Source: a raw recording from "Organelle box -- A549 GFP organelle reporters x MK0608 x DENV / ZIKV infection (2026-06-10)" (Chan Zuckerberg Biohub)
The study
Live A549 human lung adenocarcinoma cells, each well with one GFP organelle marker and one mCherry virus reporter, are filmed with or without dengue or Zika virus, and with MK-0608 (an inhibitor of viral genome replication) or its solvent DMSO.

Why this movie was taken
It is one of many fields in the collection, an uninfected, DMSO-only control to set beside the Zika-infected and drug-treated wells. Nobody chose it for what it shows. Top left: GFP-G3BP1, a stress granule marker (maximum projection, which may miss part of the cells' depth). Top right: label-free phase, one plane. Bottom left: mCherry pAL17, a Zika translocation sensor; from general knowledge, such sensors sit in the endoplasmic reticulum and move to the nucleus when cut by the viral protease. Bottom right: merge, GFP green, mCherry magenta. Spinning-disk confocal, 0.352 µm per pixel. Only 4 frames, at 0, 6, 12 and 18 h after the first, so cells may move, divide or detach unseen. Fluorescence is shown at gamma 0.7 with fixed contrast and may saturate; bleaching, drift and focus are uncorrected.

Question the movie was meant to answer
Without virus or drug, how are G3BP1 and the sensor distributed, and do they or the cells change over 18 h?

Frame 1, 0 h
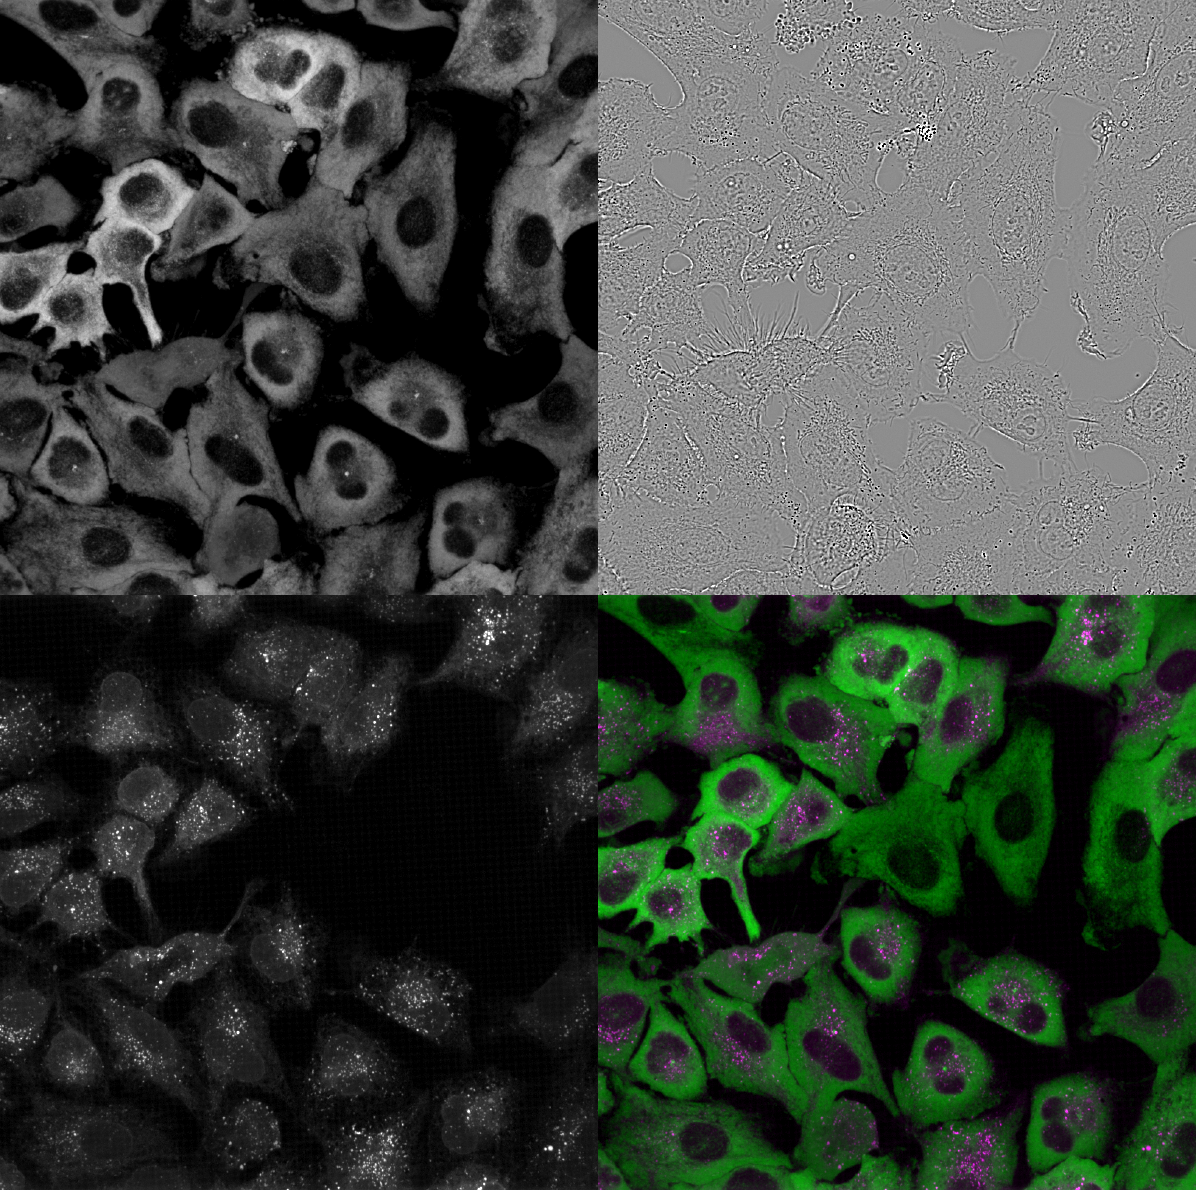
These A549 cells form a subconfluent epithelial sheet in which two reporters are ready to register an infection that never comes. G3BP1 is an RNA-binding protein that stays dispersed while translation runs normally; in other work, mRNA released from polysomes drives it to condense into stress granules [PMC10824102]. The sensor should be held at the endoplasmic reticulum until Zika protease cuts it and its mCherry moves to the nucleus. With only DMSO present, the film tests how steady both baselines are.

At the start the cells look unstressed: G3BP1 fills the cytoplasm and is largely excluded from nuclei, at levels that differ between cells. Some cells carry one or two small dots beside the nucleus, unlike the many granules of a full stress response. The sensor gives a faint lacy haze and thin nuclear rims, as expected for the endoplasmic reticulum and nuclear envelope, but numerous perinuclear puncta outshine it, perhaps mCherry collecting in lysosomes, where red proteins can outlast degradation [PMC10085801]. Faint sensor signal over nuclei cannot reflect viral cleavage here, and a patch of cells expresses almost no sensor, so they could not report.

Most cells are spread, some with two or lobed nuclei. Two lack G3BP1's dark nuclear void: a narrow cell trailing retraction fibres and a rounder one. They may be entering mitosis, but neither shows a chromosome plate, and interphase cells losing adhesion also leave such fibres [PMC10165398].

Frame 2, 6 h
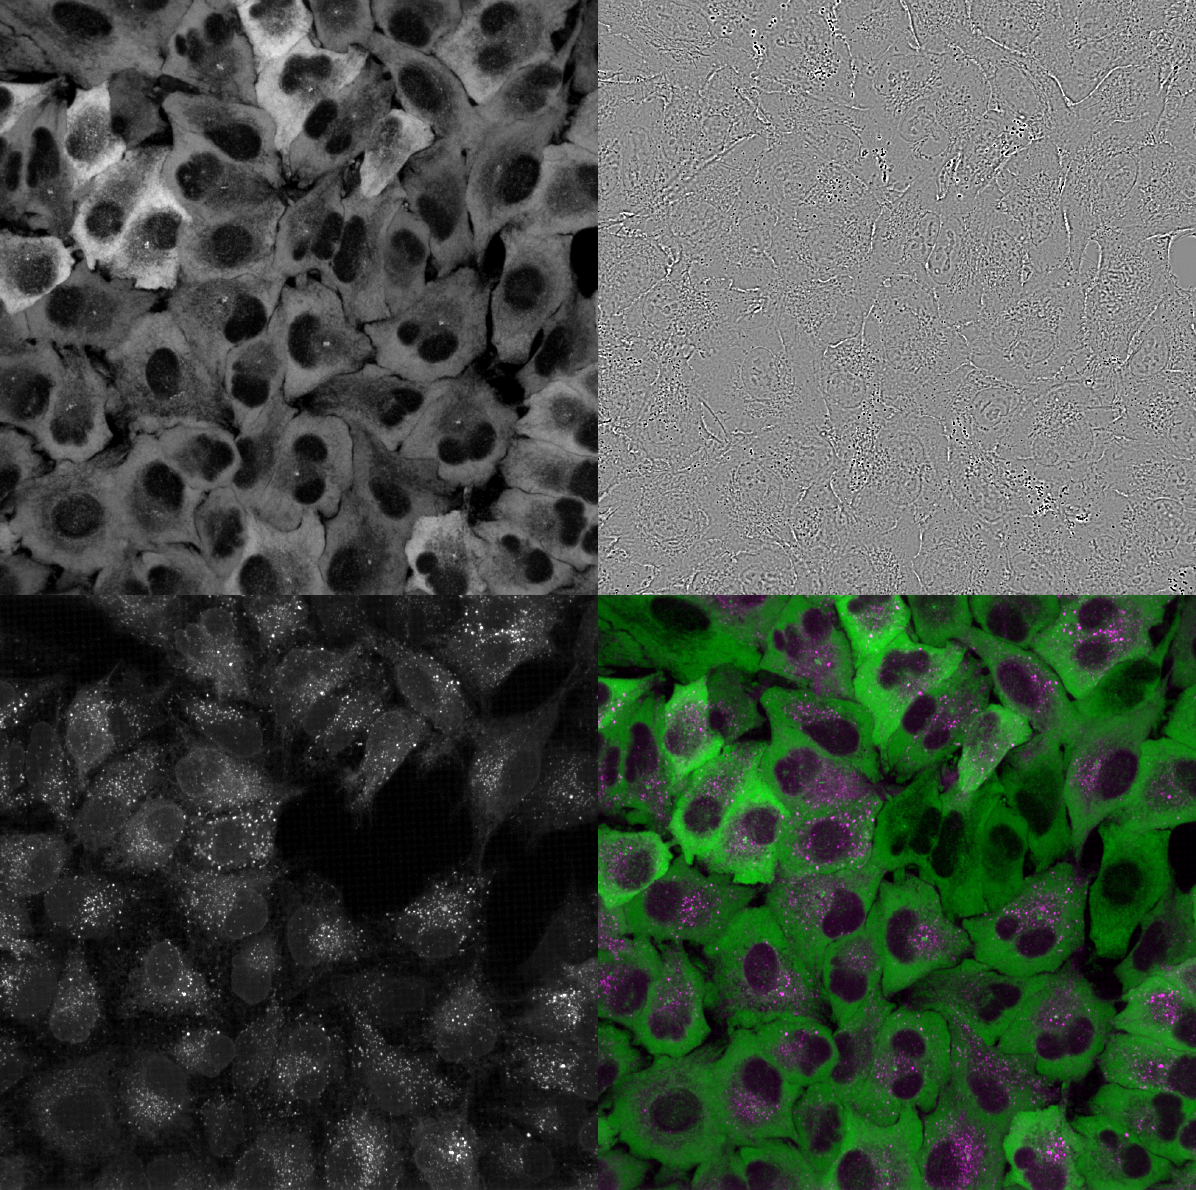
The cells have closed most of the gaps and now form a nearly confluent sheet, with about 56 nucleated cells in view against roughly 35 before. Division alone would rarely raise numbers that much in six hours, so spreading and migration into the free space probably contribute, although the unseen interval hides the routes. No cell is visibly in mitosis: every clearly visible cell shows G3BP1's dark nuclear void, including wherever the two void-less cells of the start have gone, so if those were mitotic they have finished.

Crowding has not provoked a stress response: G3BP1 remains diffuse, and its few dots still lie beside nuclei, often in a nuclear notch or between paired nuclei. That placement suggests a structure near the centrosome rather than scattered stress granules, though no marker confirms it. About a third of the cells now have paired or lobed nuclei, against about a fifth before, a rough score that depends on focus.

The sensor remains in perinuclear puncta with only faint nuclear haze, no brighter than at the start, so its baseline holds. Sensor-poor cells sit together, perhaps as related, non-expressing cells.

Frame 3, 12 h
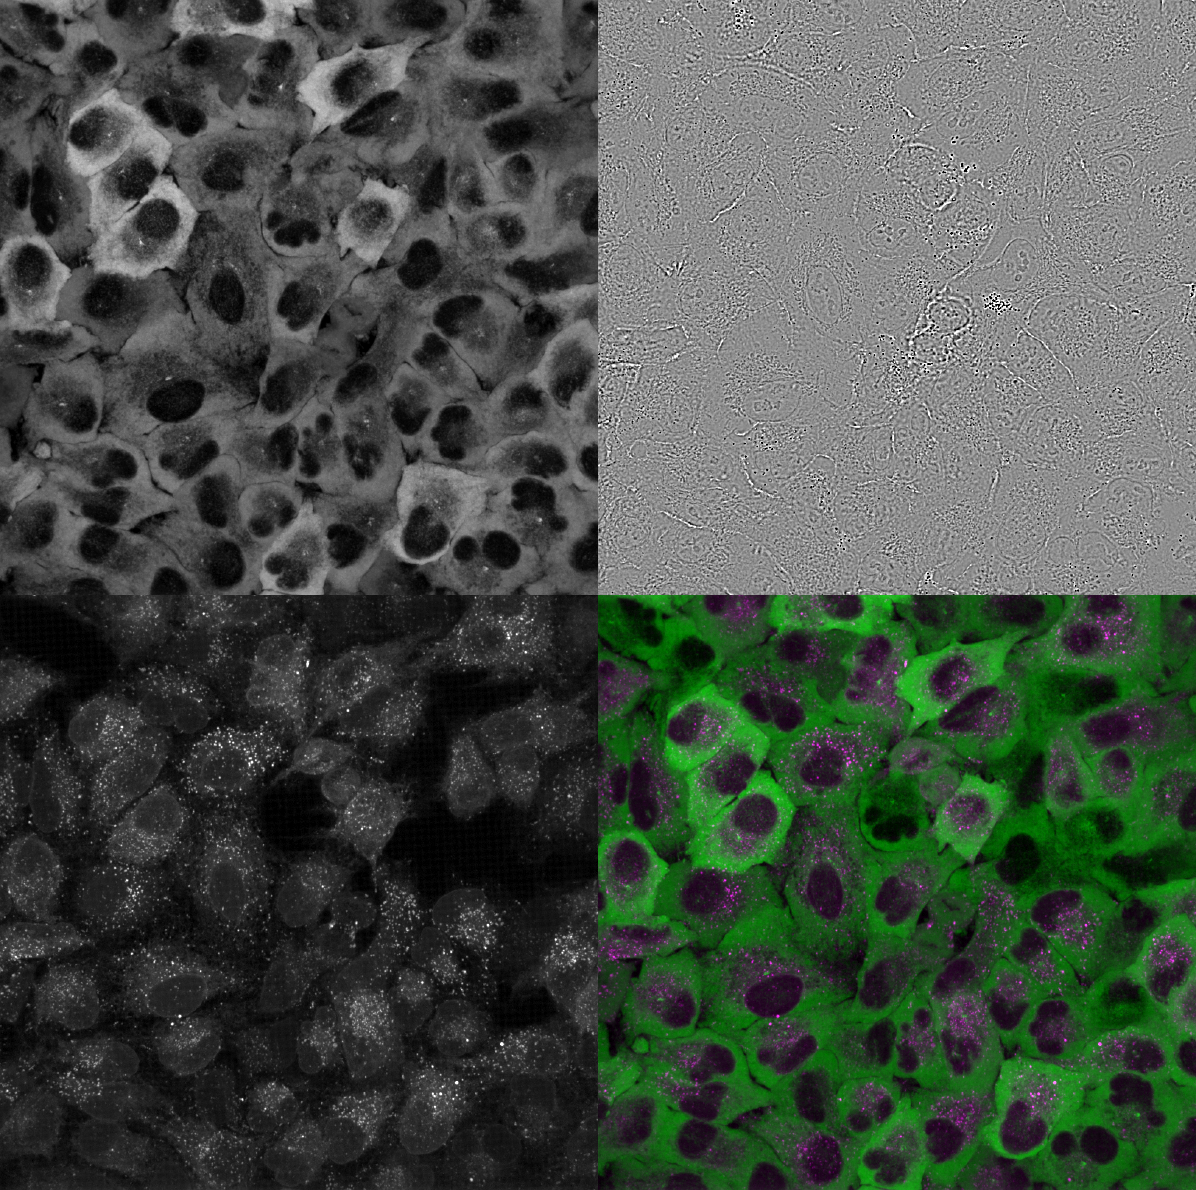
The cells keep dividing as they fill almost all the remaining gaps, and one division is caught in progress near the centre. A dim, smooth-textured cell is pinched between two refractile lobes, and in each lobe G3BP1 is excluded from a thin bar, the shape of a separated chromosome set. The bars lie about 15 µm apart and there is no ordinary nuclear void, so the cell is in late anaphase or telophase, its furrow cutting between the sets. Sensor puncta gather at the cleft, as organelles are shared between the daughters.

Nearby, two small abutting sensor-bearing bodies share a refractile outline, with patchy G3BP1 and only small, irregular voids. They could be newborn sisters respreading or a cell being lost from the sheet; no chromatin or death marker settles it.

The sheet is denser, with roughly 67 nucleated cells in view and smaller profiles. Cells still move: one compact, G3BP1-rich cell that also carries sensor appears to have shifted into the sensor-poor patch, which is now split. The sensor-poor group persists but is loosening as neighbours mix.

Elsewhere G3BP1 stays diffuse with a few dots beside nuclei, and sensor puncta persist without a rise in nuclear mCherry. Both baselines hold despite division and crowding.

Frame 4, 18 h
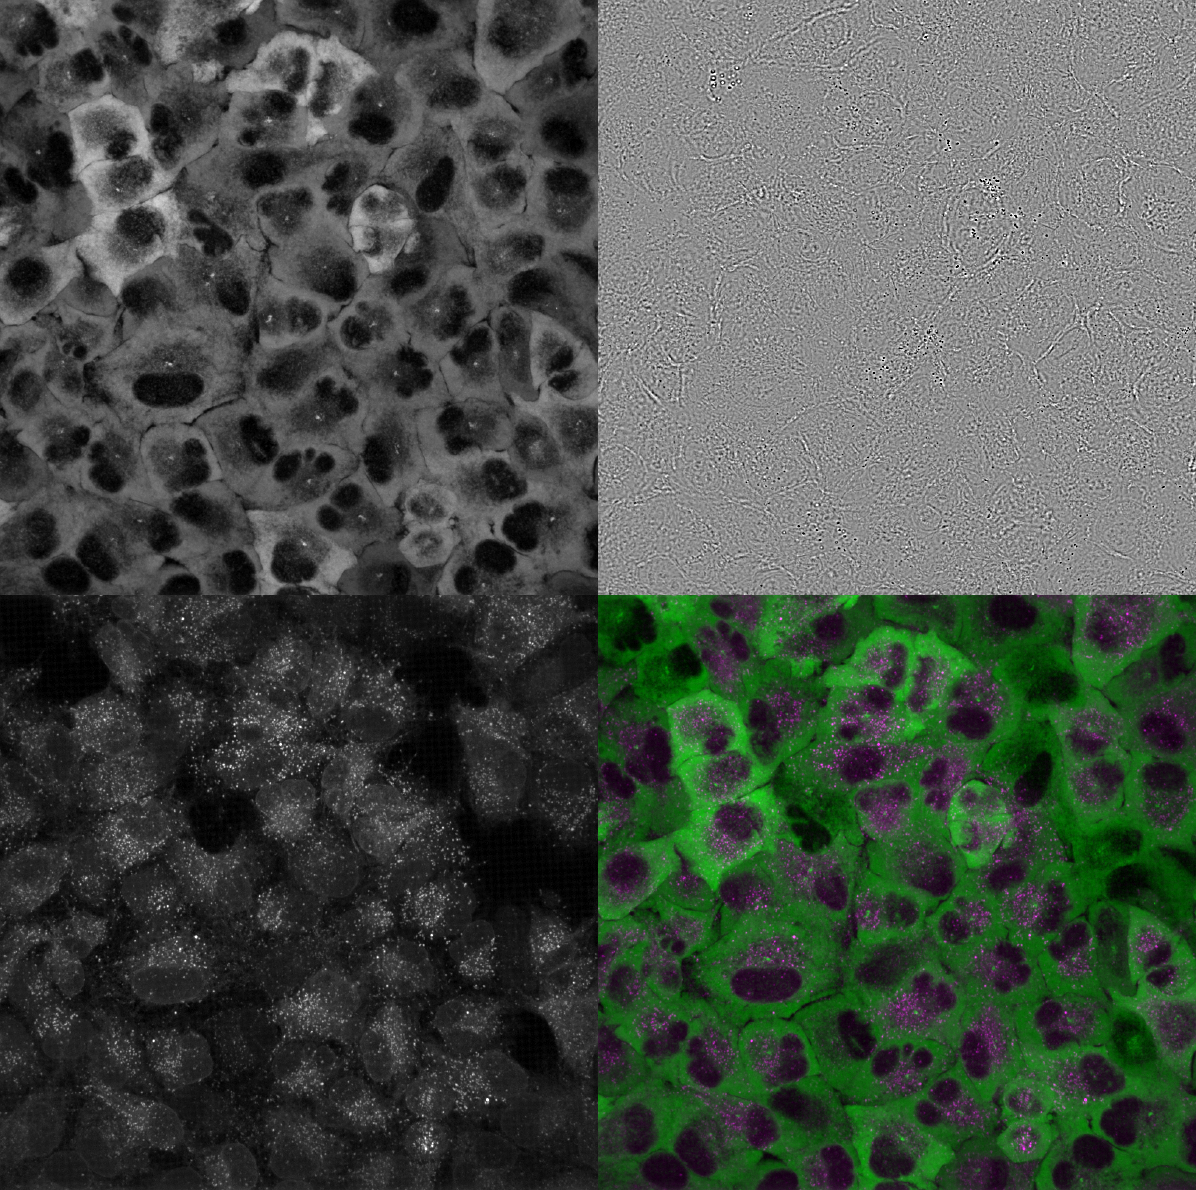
The cells have kept dividing within a sheet that is now almost closed and holds about twice as many nucleated cells as at the start. Two tightly apposed pairs of small, G3BP1-rich cells look like recent sisters: a clear boundary separates each pair, and their nuclear voids are small or partly filled, as expected if they have not yet respread. A third pair at the field's edge has voids facing each other across a thin boundary. One pair sits where the compact G3BP1-rich cell was at 12 h, so that cell probably divided, though its mitosis went unseen.

The cell that was dividing near the centre at 12 h is gone as a furrowed body. Two small interphase cells with lobed voids and clustered sensor puncta now lie there, plausibly its daughters, though six hours is too long to trace them. The two ambiguous bodies beside it have also lost their refractile outline; a sensor-bearing cell with a deeply lobed nucleus occupies that place, so neither respreading nor loss is proved.

About a third of the nuclei are lobed or paired, as at 6 h, perhaps from earlier mitotic errors or indentation by perinuclear organelles. G3BP1 dots often lie in these notches, in keeping with the centrosome-area guess.

Sensor-poor cells remain, now more dispersed. Without virus or drug, G3BP1 stays mostly diffuse and the sensor perinuclear, with no nuclear shift over 18 h; what changes is the sheet, through growth and rearrangement.

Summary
These A549 cells keep two stress- and infection-sensing reporters at baseline while building a nearly closed epithelial sheet. G3BP1 should stay dispersed while translation runs normally, and the sensor should stay out of the nucleus without viral protease. At 0 h the cells are well spread with open gaps; G3BP1 fills the cytoplasm, and sensor puncta surround the nuclei over a faint reticular haze. By 6 h the cells have closed most gaps, and they go on packing more densely: nucleated cells in view rise from roughly 35 to 56, 67 and 76. Spreading, migration and division probably all contribute. Division is seen directly at 12 h, when a furrowed cell near the centre holds two separated chromosome-shaped bars from which G3BP1 is excluded. Two possibly mitotic cells at 0 h and compact, sister-like pairs at 18 h fit with this. Two refractile bodies beside the dividing cell could be newborn sisters or a cell being lost, so death is not established. A sensor-poor group persists throughout but becomes broken up as cells rearrange. Crowding provokes no widespread G3BP1 granules or nuclear mCherry shift.

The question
The movie answers this partly: clearly for gross distribution, less so for brief or subtle changes. All four frames show G3BP1 mostly diffuse in the cytoplasm and low in nuclei, with occasional dots but no general granule response. They also show the sensor mainly as perinuclear puncta, with faint nuclear haze that does not rise; from 6 to 18 h it stays about as bright as the surrounding cytoplasm. A Zika-infected well filmed the same way shows what a response looks like: many G3BP1 granules, and nuclear-to-cytoplasmic sensor about doubled. Cell density clearly changes, most from 0 to 6 h. Puncta look finer and dimmer at 18 h, but they dim similarly in other fields, infected or not, so bleaching, focus or crowding could explain it. Six-hour gaps could hide transient granules, and one field cannot give the variation between wells.

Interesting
First, many nuclei are paired or deeply lobed, about a fifth of cells at 0 h and a quarter to a third later, with no steady rise after 6 h. This could reflect mitotic errors, crowding, or stress from imaging or reporter expression. I am confident of the shapes but unsure of the increase or cause. DNA and lamin labels, frequent imaging, and unimaged and parental controls would separate these.

Second, G3BP1 dots often sit in nuclear notches or between paired nuclei. They might be centrosome-associated material or small aggregates; confidence in a centrosomal location is low to moderate. Pericentrin staining would test it, while poly(A) RNA and eIF3 would test for stress granules.

Third, bright sensor puncta outshine the faint reticulum, while neighbouring cells lack sensor almost entirely. Lysosomal mCherry and clonal silencing or loss of the reporter are plausible; I am confident of the pattern, not the causes. LAMP1 and ER markers would locate the puncta, and sorting sensor-poor cells for transgene PCR would separate loss from silencing.

